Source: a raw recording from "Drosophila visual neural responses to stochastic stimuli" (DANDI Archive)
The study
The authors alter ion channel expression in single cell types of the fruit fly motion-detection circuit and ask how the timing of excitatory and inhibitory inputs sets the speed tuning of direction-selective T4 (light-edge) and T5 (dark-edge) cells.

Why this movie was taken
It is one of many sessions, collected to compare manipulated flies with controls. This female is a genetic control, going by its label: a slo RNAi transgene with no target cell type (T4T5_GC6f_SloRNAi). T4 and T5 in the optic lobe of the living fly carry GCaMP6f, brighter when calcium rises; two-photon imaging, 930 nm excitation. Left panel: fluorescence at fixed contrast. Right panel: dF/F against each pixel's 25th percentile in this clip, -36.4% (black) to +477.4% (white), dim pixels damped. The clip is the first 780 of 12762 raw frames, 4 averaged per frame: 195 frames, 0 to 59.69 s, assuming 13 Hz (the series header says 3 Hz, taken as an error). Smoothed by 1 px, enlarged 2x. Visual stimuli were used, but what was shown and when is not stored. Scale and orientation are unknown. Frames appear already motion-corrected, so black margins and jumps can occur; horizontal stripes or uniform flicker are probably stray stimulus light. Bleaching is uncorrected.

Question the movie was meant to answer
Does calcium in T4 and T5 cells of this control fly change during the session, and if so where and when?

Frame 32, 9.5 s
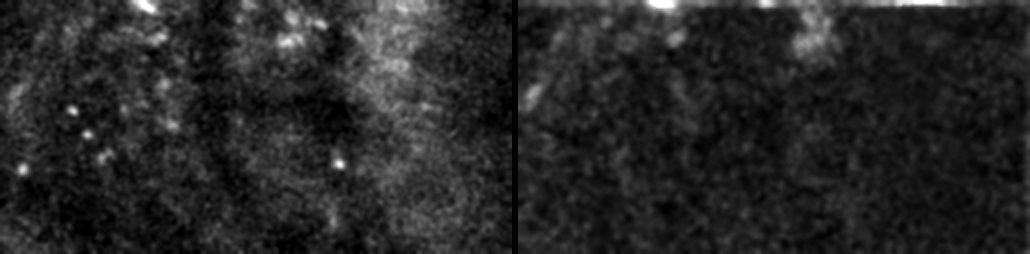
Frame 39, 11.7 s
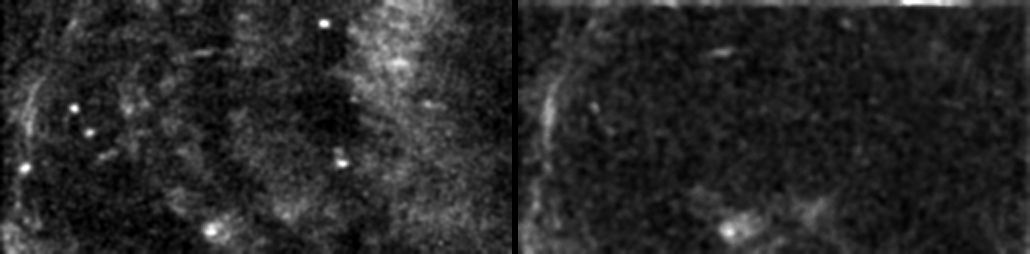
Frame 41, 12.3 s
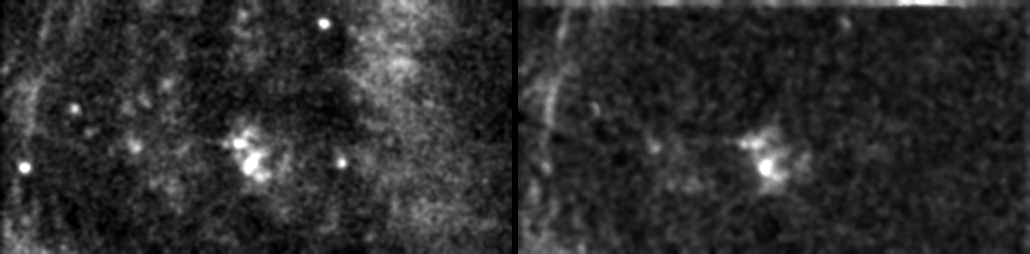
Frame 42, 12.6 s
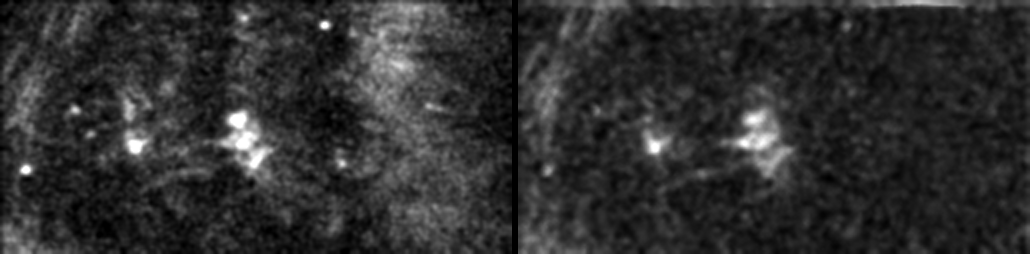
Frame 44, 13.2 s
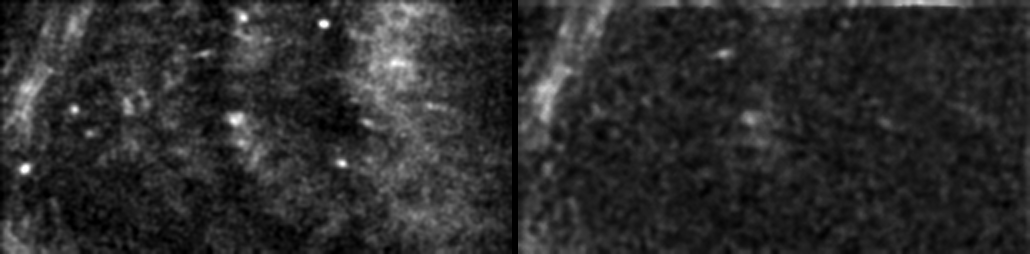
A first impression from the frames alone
Activity comes in roughly 12 s epochs, each holding two bouts about 3 to 4 s apart. Seen in the notes' onset times: groups start near 8.0, 20.6, 32.3, 45.5 and 56.0 s, and each has a later bout near 11.4, 24.0, 36.3, 48.6 and 59.1 s. The earlier notes list these bouts but not the common pattern. One edge crossing one map predicts a single sweep per map. Inference: there may be two edges per epoch, two labelled layers with receptive fields in different parts of the visual field, or a delayed second response. The different places used by the two bouts favour two layers or two receptive-field groups over simple rebound in the same cells.

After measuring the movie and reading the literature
Paired bursts partly fit a reversing visual sweep
Bursts in this fly's motion-detecting cells follow a 12-second rhythm shared with three other flies, and in two flies the order in which places light up reverses between some bursts, as if something swept across the view and back, though only about half of the early-firing places obeyed this in the one fly examined for paired bursts.

Missing first: without the stimulus log, later cycles or layer labels, neither the cause of the two bouts nor the nature of the stimulus can be tested.

T4 and T5 cells report motion direction and map visual space. The reader saw 12 s epochs with two bouts each and proposed two edges, two receptive-field groups, or a delayed response.

The 12 s rhythm is seen. Three of five other movies share it at zero lag, two do not, so it follows the stimulus. Spatial patterns match best at 48.0 s, but the clip shows that repeat once, over 13 frames.

The paired bouts are less secure. Two clusters are visible in the main fly, but whether a gap separates them depends on the threshold, and other time-matched flies lack a consistent second bout.

Reversal is the useful test. Counting connected clusters against shuffled pairings, 22 of 36 in the main fly and 25 of 26 in rec_15983282 lie on the mirror line between epochs 1 and 3; 14 of 20 and 15 of 16 do so between 2 and 3. Epochs 1 and 2 keep their order in 17 of 20 and 12 of 12. Thus in two flies something swept one way and later back (inference). Of the main fly's early-bout sites in epoch 1, 98 of 175 fire late in epoch 3, about four times chance. This favours receptive-field position over two edges or rebound.

Several results go against a clean account. Over all four reversed pairs only 163 of 322 early sites switch bout, and none of 35 in pair 1-4. The striking 511 of 512 late-to-early is mostly expected by chance. Of 168 early sites, 39 keep their time, like an onset response. Pairs 2-4 and 1-4 miss significance in the main fly and do not show reversal in rec_15983282; epochs 3 and 4 do not clearly keep order; rec_15982497 is too shaken to test and its one usable reversed pair is negative. Second responses at one place occur in 486 of 5015 site-epochs, many in a left fibre zone.

I therefore hold stimulus locking as shown in four flies, reversal as shown for some epoch pairs in two, and receptive-field position as the likelier cause of the paired bouts in one fly only (0.6). Light versus dark edges is a guess.

Averaging could not produce the shared rhythm, but smoothing and threshold affect bout separation. The nearest opened paper, PMC8769539, already images these terminals with moving edges; what remains new is only this timing. The source paper was unreadable. Interest is low.

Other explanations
1. Two edges per epoch about 3.5 s apart. If different classes saw different edges, mirror sums should differ by about 7 s (inference); medians are 45.85 (early) and 46.46 s (late), but the early group is broad (IQR 3.8 s, 52% within 0.7 s). If the same sites saw both, most should fire twice; 486 of 5015 site-epochs do. Not excluded for the left fibre zone. 0.12.

2. Delayed second response in the same cells. Same-site repeats are 2.8-14.2% by epoch, so real for a minority or due to mixed cells per site; 98 of 175 early sites switching bout under reversal argues against it as the main cause. 0.07.

3. Two layers or receptive-field groups (the reader's option). Compatible with the best explanation; layers not separable without anatomy. Included in its 0.6.

4. Response to epoch onset as the first bout. 39 of 168 early sites keep their time; a similar pattern near 8.3, 32.3, 56.3 s. 0.2 as main cause.

5. Spontaneous rhythm: below 0.02.

6. Motion or stray light: below 0.02 in the main movie; motion does confound rec_15982497 (32 frames over 4 px) and rec_15982976 (11).

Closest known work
Nearest: PMC8769539 (opened, passages read): T4/T5 terminals imaged while full-contrast dark or bright edges move at 20 deg/s in four or eight directions, four directions used to identify terminals. Same: cells, method, probably stimulus type. Differs: pseudo-random order; passages read do not describe paired bouts or mirror timing. Left as new: only the timing description of these clips, which a stimulus log would give.

PMC5047565 (opened, passages): T4/T5 terminal maps for grating directions; no bout timing.
PMC8371135 (opened, passages): receptive fields of T5 inputs; background.
PMC5582866 (abstract only): T4 ON, T5 OFF, four cardinal subtypes.
PMC6797552 (abstract only): map inversion between medulla and lobula; could explain separate sweeps in one plane, untested.

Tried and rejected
Corrected on review: 'order of many pairs flips' and 'few respond twice' were too strong, and 511 of 512 had been given without its chance level. Sites are overlapping smoothed pixels, so I added a cluster-level shuffle test with frames moved over 4 px removed. It upheld reversal in 2 flies and removed rec_15982497 as support: its near-constant peak-time sum rested on a movie with shifts up to 26 px, and only 3 clean clusters remain for pair 1-3.

Comparison movies off the schedule: rec_15982537 gives mirror 2 of 26 (p 0.41) for 1-3, as expected, but same-time 17 of 26 (p 0.01), so the same-time test alone is not specific. rec_15982334 gives mirror 1 of 7.

Processing: the 12 s and 48 s repeats cannot come from 4-frame averaging (0.31 s) or the per-pixel baseline, given shared timing across flies (inference). The display threshold can create or hide the gap between bouts, smoothing mixes cells, and the excerpt (780 of 12762 raw frames) shows one cycle and a quarter. Not runnable: stimulus log, edge speed, later cycles, layer identity.

